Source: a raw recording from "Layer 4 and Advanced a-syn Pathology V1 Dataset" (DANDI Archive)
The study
Alpha-synuclein preformed fibrils, which seed Lewy-like aggregates, were injected into mouse primary visual cortex (V1), and neuronal calcium was imaged there in vivo: in layer 4 at 3-6 months after injection, and in another mouse line at a later stage. The files do not say which mice got fibrils and which, if any, were controls.

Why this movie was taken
It is one of many recordings made to follow V1 activity. It shows live Scnn1a-Cre:GCaMP8s mouse 1004, 4 months after injection, in a visual stimulation run (labelled DG, read as drifting gratings; stimulus times not stored). Two-photon imaging of GCaMP8s, targeted mainly to layer 4 excitatory neurons; it brightens when they fire and does not label aggregates. Left: fluorescence, fixed contrast. Right: dF/F of the same field against each pixel's 30th percentile in the clip, 0% (black) to +105% (white); fine speckle is noise, embossed edges are tissue motion. The clip is an excerpt (raw frames 360-959 of 1500, 10 Hz), 4 frames averaged, 0.4 s per movie frame, 59.6 s in all. Frames were rigidly aligned (largest shift 3 px) and smoothed; bleaching was not corrected. Scale not recorded; the picture may be rotated or mirrored.

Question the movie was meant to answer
Which labelled cells, if any, change in calcium signal during the run, when, and are the changes shared between cells or separate?

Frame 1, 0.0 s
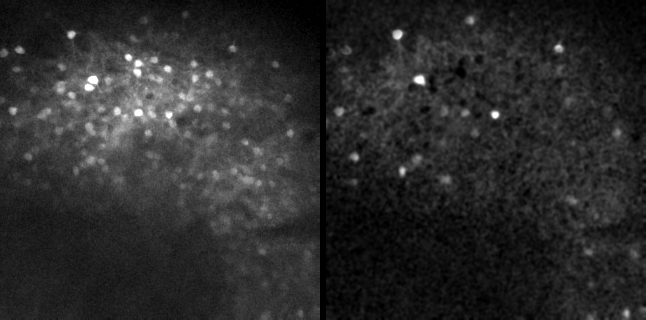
These are mostly layer 4 excitatory neurons of mouse V1, the main cortical targets of visual input from the thalamus. When such a cell fires, calcium enters through voltage-gated channels and binds GCaMP8s, so the soma brightens within a fraction of a second and fades more slowly. In healthy mouse V1, neurons with different orientation preferences are intermingled, so a drifting grating usually recruits scattered cells rather than a patch. The run can show who responds and whether cells respond together. Alpha-synuclein aggregates might disturb this, but they are unlabelled and this mouse's treatment is unknown.

At this moment scattered neurons are active inside a shared rise. About a dozen somata stand well above their own baselines, a few near or above a doubling, while the neuropil between them is raised by about a fifth across the labelled region, so many dendrites and axons are probably active too. In one close pair of bright cells, one soma is strongly elevated and its touching partner is not, which argues against a local wave or tissue movement. Several cells that are bright in raw fluorescence sit at or below baseline in dF/F, so their brightness probably reflects indicator level or resting calcium. The sparsely labelled lower region may lack expressing cells or lie out of focus. One frame cannot say whether these active cells share a trigger.

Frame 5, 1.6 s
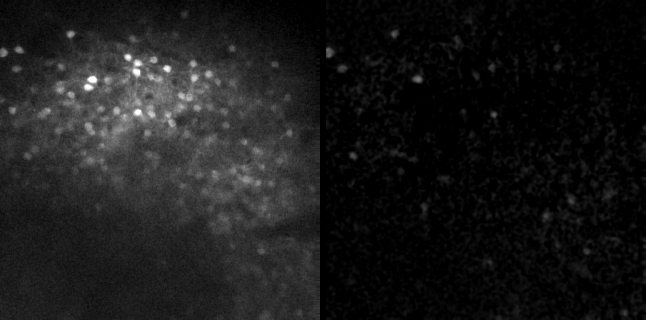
The cells active at the start are falling quiet together: their somata lose calcium over about 1.6 s, as expected when firing stops or drops and calcium is cleared while GCaMP8s releases it. The decline is not identical in every cell. One outlying soma loses nearly half its signal within 0.4 s and almost all by 0.8 s, whereas the active member of the close pair and the bright central cell stay high at 0.4 s, then fade steadily to a weak remainder. They probably fired more or stopped later.

The neuropil sinks over the same period, from about +20% to baseline, so summed activity in dendrites and axons probably fell too, though a slight focus change could contribute. This overlap hints at a shared drive ending, perhaps a grating or an aroused state, but without stimulus times neither can be assigned.

Against this trend, a soma at the field's edge rises from about 0.8 s and stays modestly elevated, so recruitment is at least partly cell-specific.

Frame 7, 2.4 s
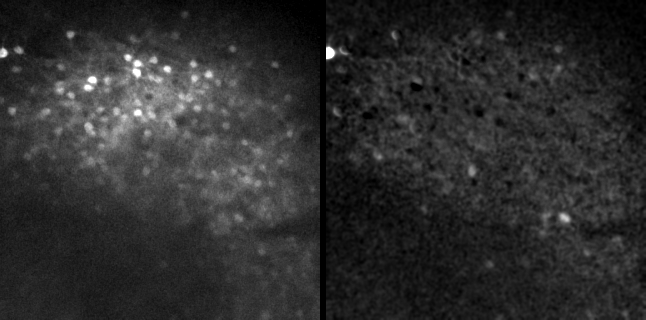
The network becomes active again, and the brain shifts a little as it does. After a quiet 2.0 s, the neuropil brightens by about a fifth within 0.4 s, as when calcium enters many dendrites and axons together under a shared visual or arousal-related drive. The rise is proportionally almost as large in the sparsely labelled lower region, and sideways displacement left after alignment is only a few percent of a soma's width, so such a small slide would not explain it; a depth change could still add to it. Several somata do turn dark or gain a bright rim on one side, including the fading member of the close pair. Real silencing would not produce such paired edges, so these cells have probably slid slightly or left focus.

The edge soma, only modestly elevated before, jumps strongly, which suggests firing, although displacement at the border may add to it. Two other isolated somata also brighten, one mid-field and one lower; firing or entry into focus could explain either. In awake mice, body movement often brings brain motion and arousal together, but no behaviour is shown here. Whether these changes outlast the motion will help separate the explanations.

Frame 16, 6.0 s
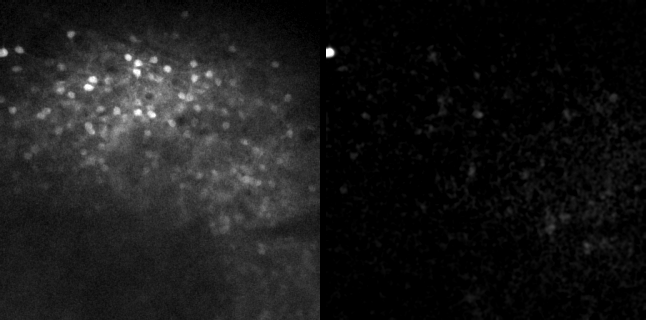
The imaged tissue comes back into place after a passing depth change, while several neurons keep their calcium. From 3.2 to 4.0 s, many neighbouring upper somata appear as dark discs at or below baseline, and the brightest lose contrast against their surroundings even as the neuropil stays raised. They regain it by about 4.4 s. Simultaneous silencing of so many cells is unlikely; they probably slipped partly out of the focal plane, though others may simply have stayed at baseline under brighter neuropil.

The neuropil dips at 3.6 s, rebounds at 4.0 s, then falls to near baseline by 6.0 s. The rebound came while the somata were still dark, and part of the rise outlasted their recovery, so shared activity remains likely.

The edge soma stays very strongly elevated after the tissue settles, which favours sustained or repeated firing over displacement; the saturated display hides any partial decay. The mid-field and lower somata both fade gradually over about 3 s instead of vanishing as focus returns, so they too probably fired. One upper soma brightens mainly around 3.2-4.0 s, among the displaced cells, so entry into focus may explain it.

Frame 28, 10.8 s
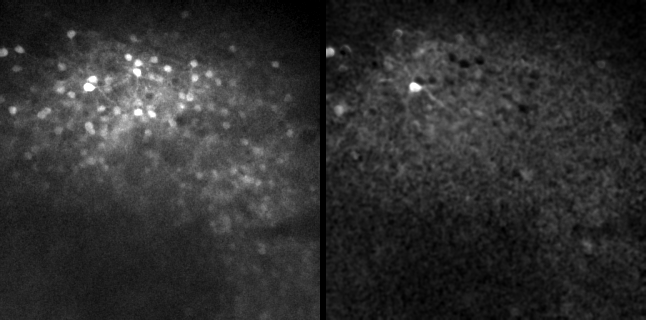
One neuron of the close pair fires strongly, just after the surrounding neuropil becomes more active. This is the member that was quiet at the start; its formerly active partner stays dark. Its soma stayed at or below baseline through 10.4 s, when the neuropil had already risen by nearly a fifth, then jumps to about twice its baseline fluorescence at 10.8 s as the neuropil reaches +25%. Network drive leading the spikes would fit. A thin process, probably a dendrite, lights up with it, as expected if spikes spread back into the dendrites. Some upper somata show rims and dark discs, so the tissue has shifted slightly, but that alone would not light one cell of a touching pair.

Before this, the field was nearly silent at 6.8 s. Separate cells then took turns during weaker neuropil rises near 7.6 and 9.2 s: one soma was raised mainly at 7.6 s, another peaked near 8.8 s and a lower one near 8.8-9.2 s. The edge soma dims from 9.6 s, probably as its firing subsides.

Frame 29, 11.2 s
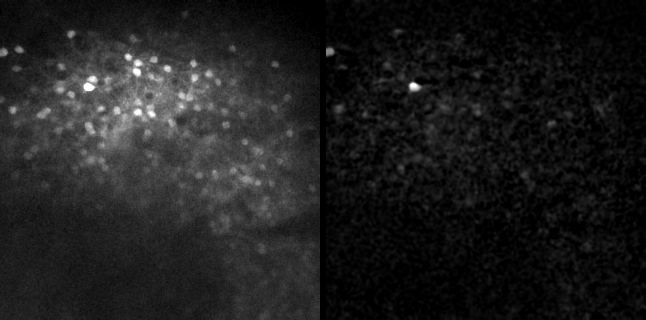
The firing neuron of the close pair stays strongly active while the activity around it collapses, so its response has separated from the neuropil rise. Its soma remains near the top of the dF/F range, with only slightly greyer edges, and its partner stays dark. The cell is probably still firing, or its calcium has only begun to clear.

The thin process beside it has almost vanished. Dendrites generally clear calcium faster than somata because they have more membrane for their volume, but a small focus change could also hide so fine a structure.

The neuropil falls from about +25% to +7% within 0.4 s, in the densely and sparsely labelled regions alike. That matches the indicator's own speed (jGCaMP8s half-decay about 0.2 s in fly visual neurons, PMC10060165), so an abrupt end to shared input is enough to explain it; the image lines up equally well before and after, leaving little need for tissue settling. The edge soma remains elevated, so its activity has not ended. A few other somata are only faintly raised, too weak to call a shared response.

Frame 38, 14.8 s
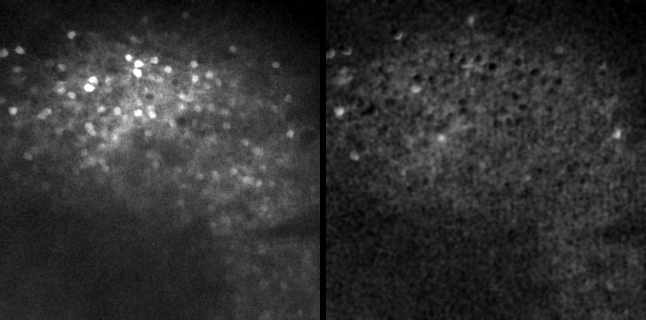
Shared activity returns after the field falls nearly silent. The firing cell of the close pair fades gradually from 11.2 to 13.6 s, and the edge soma dims to almost nothing. GCaMP8s usually decays faster than this after brief firing, so the pair cell's spiking probably tapered off rather than stopping abruptly.

From 14.0 s the neuropil brightens across the labelled region, reaching about +19% at 14.4 s and +25% at 14.8 s, and several separate somata rise with it: one near each side of the field and one mid-field, which leads at 14.0 s. A thin process, probably a dendrite, leads to one of the side cells. At 14.4 s the tissue is still as well aligned as in quiet moments; crescent rims and many dark discs appear only at 14.8 s. Activity leading the visible motion favours real shared drive, perhaps visual or arousal-related, although an early, small focus change remains possible.

The brightest somata keep their contrast at 14.8 s, so most of the discs are probably somata that stayed at baseline while the surrounding neuropil rose. The pair cell gains signal on one side; motion or renewed firing could each explain that, and one frame cannot decide.

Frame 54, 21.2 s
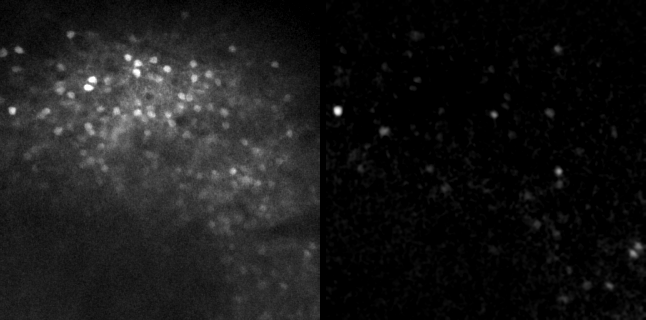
A long shared activation recruits different sets of neurons in turn, in two waves, the second larger. The neuropil stays raised by about 13-25% until 17.6 s. The lower soma rises sharply by 15.2 s and a mid-field soma at 16.0 s. Both are weaker by 16.8 s, and the lower one fades over several seconds, consistent with short bursts followed by calcium clearance. The pair cell's gain fills its whole soma and lasts to 17.6 s, so it had probably started firing again, and its partner rises at 18.4-18.8 s, when rims make its size uncertain.

After a dip at 18.0 s, neuropil peaks at about +30% at 18.8 s with a second set: a soma at one side of the field that was already raised at 14.8 s, two isolated somata on the opposite side and several neighbours below them, extending into the sparsely labelled corner. Another soma joins at 20.0 s and the central cell only at 20.4 s. Such separate, overlapping onsets suggest a common drive filtered by each cell's own tuning or inputs, though no stimulus can be assigned.

Neuropil collapses by 21.2 s, and rims and dark discs vanish too. Displacement was at its largest near 18.8 s, so motion may have added to that peak. The side soma remains strong and the corner somata still stand out in the settled tissue, favouring real firing. The corner therefore does contain expressing, active cells.

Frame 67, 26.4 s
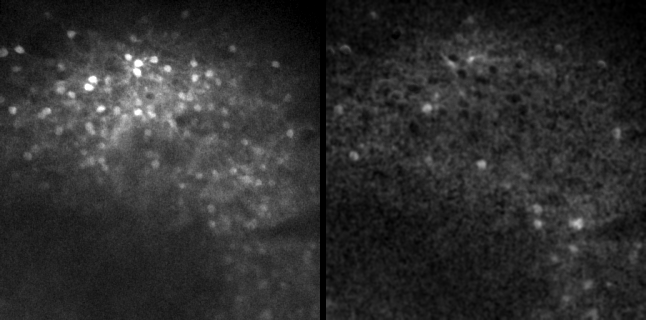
Two bouts of shared activity recruit some of the same neurons, separated by a quieter spell. First the earlier responders finish: the side soma drops steeply by 21.6 s and fades with the corner somata to 22.8 s, leaving the field nearly silent. Neuropil rises from 23.2 s and peaks at about +18% at 23.6 s, when one mid-field soma brightens strongly and the central cell joins; a pair of lower somata peaks by 24.0 s. The neuropil is near baseline by 24.4 s, yet the mid-field soma and lower pair keep a weak signal through 25.6 s, which favours real calcium over a passing focus change.

At 26.4 s the neuropil rises again, slightly more, and the mid-field soma and lower pair recover with it. New cells join: a neighbour of the lower pair, which becomes the brightest of the three, and several scattered somata toward both sides. One of these, near the upper cluster, is also clearly brighter in raw fluorescence.

The repeat suggests a recurring common input reaching the same cells, but two bouts cannot establish a stimulus rhythm. Dark discs and bright edges in the upper cluster show renewed motion, so the second neuropil rise, and some of the somatic gain, may be partly displacement.

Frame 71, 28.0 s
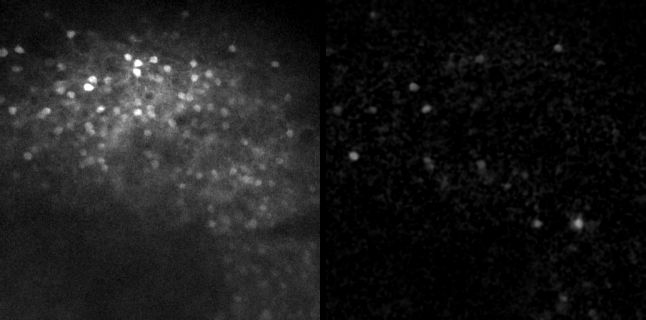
The bout is ending, and its cells separate according to how long each one's calcium outlasts the shared rise. The neuropil falls by 27.2 s, recovers slightly at 27.6 s, then drops to near baseline at 28.0 s as the rims and dark discs disappear. Tissue settling may contribute to that last drop, but GCaMP8s is fast enough to follow it without help.

Several somata stay raised in the settled tissue: the neighbour of the lower pair, now the strongest lower cell, one member of that pair more weakly, the soma near the upper cluster, and a soma toward one side, which peaked as late as 27.6 s. This persistence strengthens the case that their gain at 26.4 s was mainly real calcium. The mid-field soma fades steadily to a weak remainder, while the pair's other member and a soma on the opposite side are nearly gone, probably because they fired less or stopped sooner.

One member of the close pair climbs slowly from 26.8 s to a modest peak at 27.6 s and also brightens in raw fluorescence. Its late rise suggests firing on its own schedule rather than with the bout.

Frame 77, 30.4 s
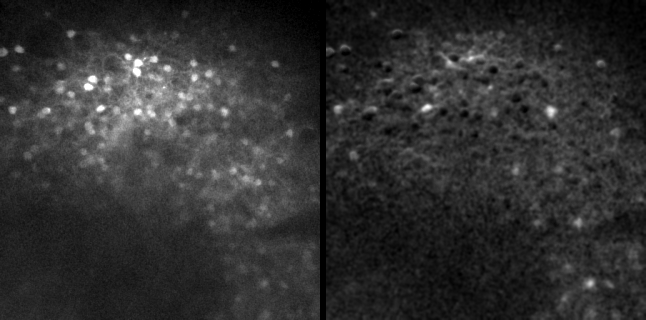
The network passes from near silence into a new bout. The last bout's cells finish first: the close-pair member fades over 28.4-28.8 s, so its late activity was brief. A neighbouring soma flickers up as it fades, and by 29.2 s only traces remain, including in the lower group.

At 29.6 s, before obvious tissue motion, the central soma and one in the sparsely labelled corner brighten while most others stay quiet. That timing favours firing. The central cell has largely faded by 30.4 s, whereas the corner cell stays high and the neighbour of the lower pair regains moderate signal, so part of the earlier group is active again.

Neuropil rises in steps, to about +5, +12 and +25% at 29.6, 30.0 and 30.4 s, as a growing shared drive could cause. Rims and crescents at 30.4 s show that the brain has now moved, so the last step, and the bright processes in the upper cluster, are ambiguous. Two somata on either side of the central cell also jump at 30.4 s in raw signal. One is the soma near the upper cluster that joined the last bout, so it is recruited twice. They probably fired, but whether the signal persists once the tissue settles must decide it.

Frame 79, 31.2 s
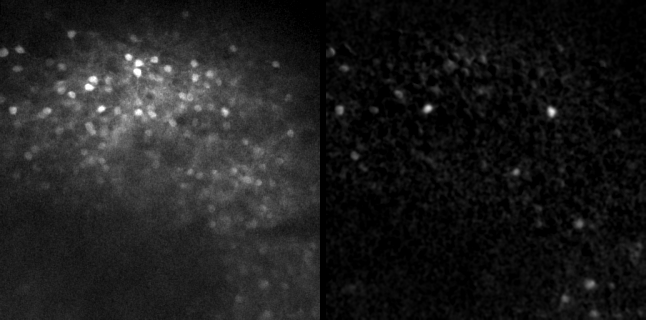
The two neurons on either side of the central cell were genuinely firing: their somata stay strong through 30.8 s and remain the brightest in dF/F at 31.2 s, after the tissue has mostly settled. This answers the doubt left at 30.4 s, since a passing displacement should have faded with the rims and dark discs. Their firing probably continued or had only just eased.

Other cells follow their own course. A mid-field soma peaks at 30.8 s and is already weaker by 31.2 s, suggesting a shorter burst. The active corner soma persists, and a neighbour that stands out by 30.8 s stays raised, while the neighbour of the lower pair outlasts both pair members.

Neuropil is still raised at 30.8 s, then falls from about +18% to +5% within 0.4 s. A drop this fast is within the indicator's own decay, though the image was clearly displaced at 30.4-30.8 s, so settling may add to it. The bright processes in the upper cluster had already broken up by 30.8 s, so they were brief dendritic signals or a focus change. The bout thus leaves a sparse, scattered set of active cells rather than a patch.

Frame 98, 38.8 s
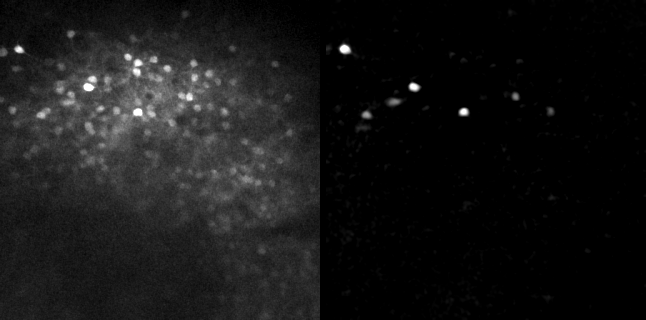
A new bout recruits a partly different set of neurons, after the last bout's cells clear most of their calcium. The two neurons on either side of the central cell fade to weak remainders by 33.6 s, when the field is nearly silent. Neuropil then stays raised by roughly 9-19% from 34.8 to 37.2 s. Within it, a soma at the field's edge peaks at 35.2 s and is nearly gone by 36.4 s, as a soma toward one side begins to rise. One of the two flanking cells fires strongly again at 36.8-37.2 s, standing out even as the neuropil dips; the other does not.

At 37.6 s the side soma, one member of the close pair and a third upper cell flare together. Thin processes, probably dendrites, light up around the pair cell, and the neuropil reaches about +22%. Dark discs accompany it, so motion may add to that rise. A central soma and an isolated outlying one become intense one step later, at 38.0 s.

By 38.8 s the neuropil is silent, yet the pair cell and these two late cells stay bright, which favours real firing. The side soma and third cell have faded, and the flanking cell is down to a modest signal. The onsets, spread over about 2 s, fit staggered, cell-specific firing within a shared bout.

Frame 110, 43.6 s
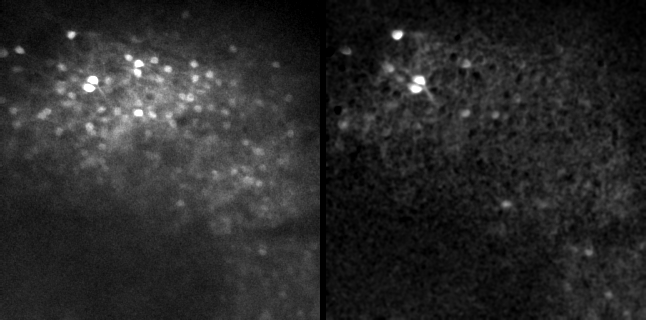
Two closely spaced surges recruit new neurons after the last bout's cells lose much of their calcium. The outlying soma, pair cell and central soma fade steadily to 40.4 s, consistent with firing that has stopped or slowed.

At 41.2 s a neuron at the upper margin fires intensely, and branching processes converging on its soma, probably dendrites, light up with it. Most of that arbor fades by 42.0 s while the soma stays near saturation through 42.8 s and is still strong at 43.6 s, again fitting faster dendritic clearance, though focus may contribute.

One step later, at 41.6 s, both members of the close pair are bright with a thin process beside them. The silent partner rises from near baseline to about +80% in 0.4 s, while the other adds to its lingering signal. Both weaken by 42.4 s, then flare together again, more strongly, by 43.6 s. Each had earlier been active without the other, so their coupling is occasional, perhaps through shared input.

Neuropil rises by about 15-18% at 41.2-41.6 s and again at 43.6 s, and an isolated lower soma and corner cells are raised around both surges. This suggests a recurring common drive, but the tissue has shifted at 43.6 s, so motion may inflate that rise.

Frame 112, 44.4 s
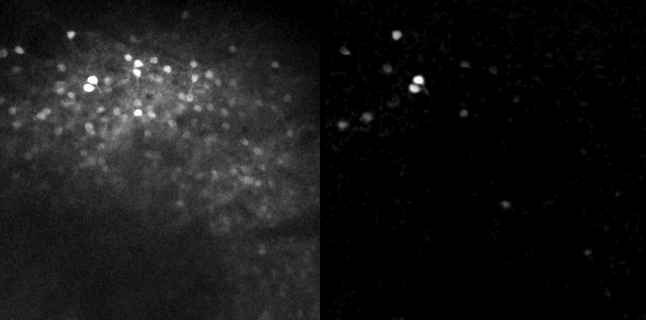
The surge is ending, and the close pair's joint activity outlasts it. Both somata stay strong as neuropil falls in two steps, to near baseline by 44.4 s, and the dark discs disappear. Their persistence in settled tissue makes real firing in both the best explanation for the flare, though only one member remains fully saturated; the other has begun to dim, so it probably fired less or stopped sooner.

The thin process stays bright at 44.0 s, after most motion signs have gone, then shrinks to a short stub beside the somata. That supports a dendritic calcium signal clearing faster than the somatic one, although a slight focus change could still hide it.

The upper-margin neuron fades steadily, as do the central and isolated lower somata, while one mid-field soma is nearly gone by 44.0 s. Against this decline, a soma toward one side peaks late, at 44.0 s, and its neighbour holds a modest level as the neuropil falls away, suggesting cell-specific firing that outlasts the surge.

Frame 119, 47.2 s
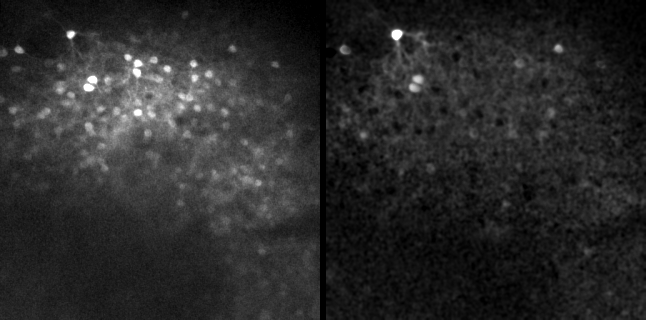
A quiet spell gives way to a new surge that recruits the upper-margin neuron again. From 44.4 to 45.6 s the close pair dims in both members and the neighbouring side somata nearly vanish, as expected when firing stops or slows and calcium clears. The upper-margin soma keeps a clear residual signal, so its calcium had not fully recovered or it was still firing weakly.

Neuropil rises in steps from 46.4 s, as an isolated upper soma on the opposite side brightens and then persists. Both pair members recover at 46.8 s, one of them to about +85%, with a thin process that is lost by 47.2 s. Only then does the upper-margin neuron saturate, its branching dendrites lighting up in raw signal too. Strong firing about 6 s after its last burst is the best explanation. Last time it led the pair's flare; now it follows, which argues against a fixed sequence.

The tissue stays almost as well aligned as in quiet moments and shows few rims, while neuropil reaches about +19%. This surge is therefore better evidence than most that the neuropil rise is real shared activity, with plain dark discs where somata stayed quiet.

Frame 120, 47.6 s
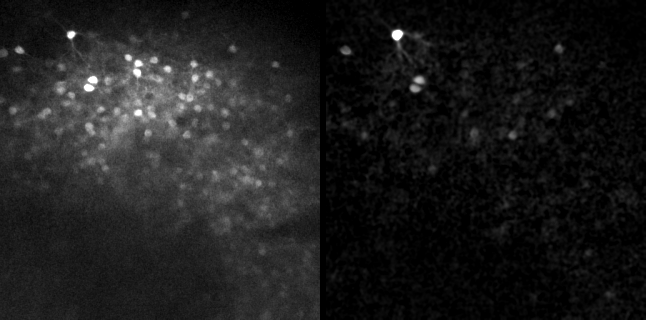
The surge's neuropil component collapses, while the upper-margin neuron probably continues to fire or has only just stopped. Its soma stays saturated, and its proximal dendrites remain lit where they leave the soma, although the sideways process and finer branches have weakened. This strengthens the case for real spiking. Thicker proximal dendrites generally clear calcium more slowly than fine branches, which would fit, but focus may also hide the thin ones.

Both members of the close pair keep a moderate signal, falling only about as much as the neuropil around them, so their gain at 46.8 s was probably mostly real calcium.

The isolated upper soma on the opposite side falls to a modest signal, suggesting a shorter burst. One mid-field soma instead becomes slightly clearer as the neuropil falls, hinting at late firing of its own. The neuropil drops from about +19% to +6% in 0.4 s with the tissue steady throughout. A sudden end to shared synaptic input, followed at the indicator's own decay, would explain that without any settling of the tissue.

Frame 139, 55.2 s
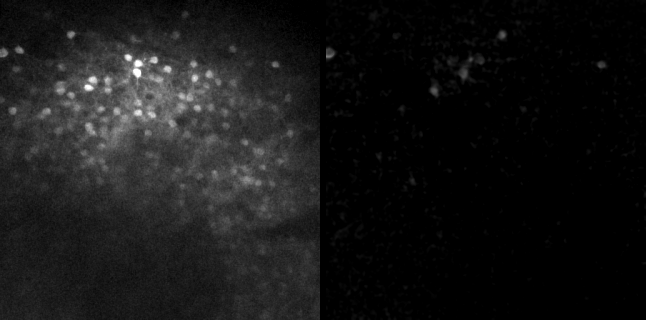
The last surge's cells wind down, and a few other neurons then become active with little shared neuropil activity. The upper-margin neuron stays near saturation to 49.2 s, with its dendrites already dark, then declines to a trace by 55.2 s. That tail is long for GCaMP8s, so its firing probably tapered off, although the strong load could also slow calcium clearance. The close pair separates again: one member regains signal at 48.4-48.8 s while the other keeps dimming, and both are nearly gone by 52.8 s. The outlying soma and the side soma also show modest rises at 48.4 and 49.2 s, with neuropil raised only about 5%, although slight motion at that time limits confidence.

A mid-field soma with a short process, probably a dendrite, is raised at 52.8 s and gone by 54.0 s, suggesting a brief burst. A soma at the field's edge, an outlying soma and an upper soma appear around 52.8 s and persist. By 55.2 s one cell of the tight upper group and a soma between it and the pair have joined them, all modestly. Without a broad neuropil rise, this looks like separate low-rate firing, although such slow, weak gains could also come from gradual focus drift.

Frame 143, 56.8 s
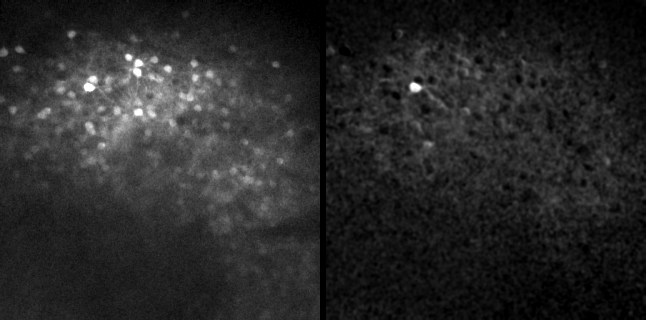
One member of the close pair fires strongly as a new surge begins, while its partner stays silent. Both somata were still dark at 56.4 s; by 56.8 s one saturates in dF/F and brightens clearly in raw signal, and a thin process, probably a dendrite, lights up with it. Displacement alone would hardly do this to a single cell. The pair has again separated, so its members share activity only sometimes.

Neuropil rises in steps at 56.4 and 56.8 s, just before and then with the firing, as growing shared drive would predict. Dark discs and crescents appear over the same steps, so motion may contribute. A lower soma also brightens at 56.8 s in raw signal and may be firing.

The modestly active cells mostly fade, several starting by 56.0 s, although the soma between the pair and the tight group holds until then. Most of its signal disappears as the tissue shifts at 56.4 s, so calcium clearance and lost focus cannot be separated there.

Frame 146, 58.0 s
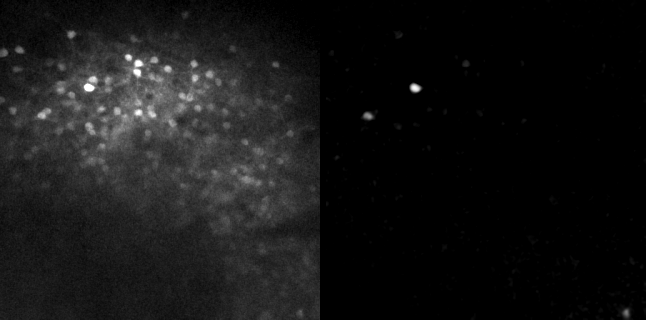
The surge collapses while a few neurons keep their calcium, again separating individual firing from the shared rise. The active member of the close pair stays saturated through 57.6 s and has barely dimmed by 58.0 s in settled tissue, confirming real firing; its partner remains silent. Its dendrite-like process is still lit at 57.2 s, with a possible side branch, but disappears by 57.6 s, fitting faster dendritic clearance, although settling may also hide it.

A soma toward one side jumps at 57.2 s, one step after the pair cell, then fades steadily, suggesting a shorter burst. A corner soma appears faintly at 57.2 s and strengthens as the neuropil falls, so it is probably firing on its own schedule.

A mottled signal lingers in the upper region at 57.6 s, but overall neuropil is already at baseline and the tissue is still slightly displaced, so those patches are more probably cell edges out of register than lasting activity. The lower soma noted at 56.8 s loses most of its signal within 0.4 s, so passing displacement now seems at least as likely as firing.

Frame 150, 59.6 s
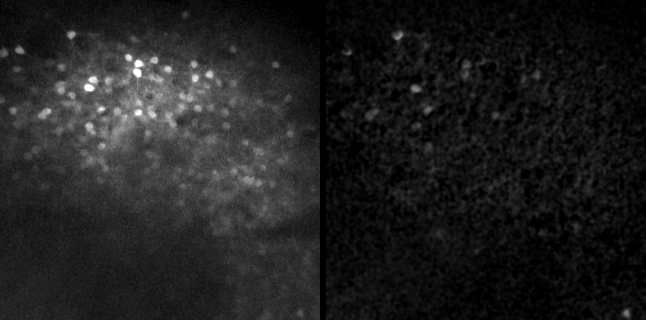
The pair cell winds down while a new shared rise is just beginning as the clip ends. Its soma fades steadily from 58.0 s, as expected when firing stops or slows and calcium clears, and its partner stays silent. The side soma drops to a weak remainder by 58.8 s, whereas the corner soma dims little, so it probably fired longer.

From 58.4 to 59.2 s, two adjacent tight-group cells and a few somata below the pair rise weakly, in quiet neuropil and with little visible motion. Low-rate firing would fit, but so would slow focus drift. Neuropil rises broadly, by about 8%, only at 59.6 s, when rims and dark discs return. The crescent on the upper-margin neuron is therefore probably displacement, and no later frame can test it.

Across the clip, individual neurons burst on their own schedules, partly grouped within recurring surges whose membership changes. The surges suggest shared drive, sometimes accompanied but not simply explained by motion; neither gratings nor alpha-synuclein pathology can be assigned as the cause.

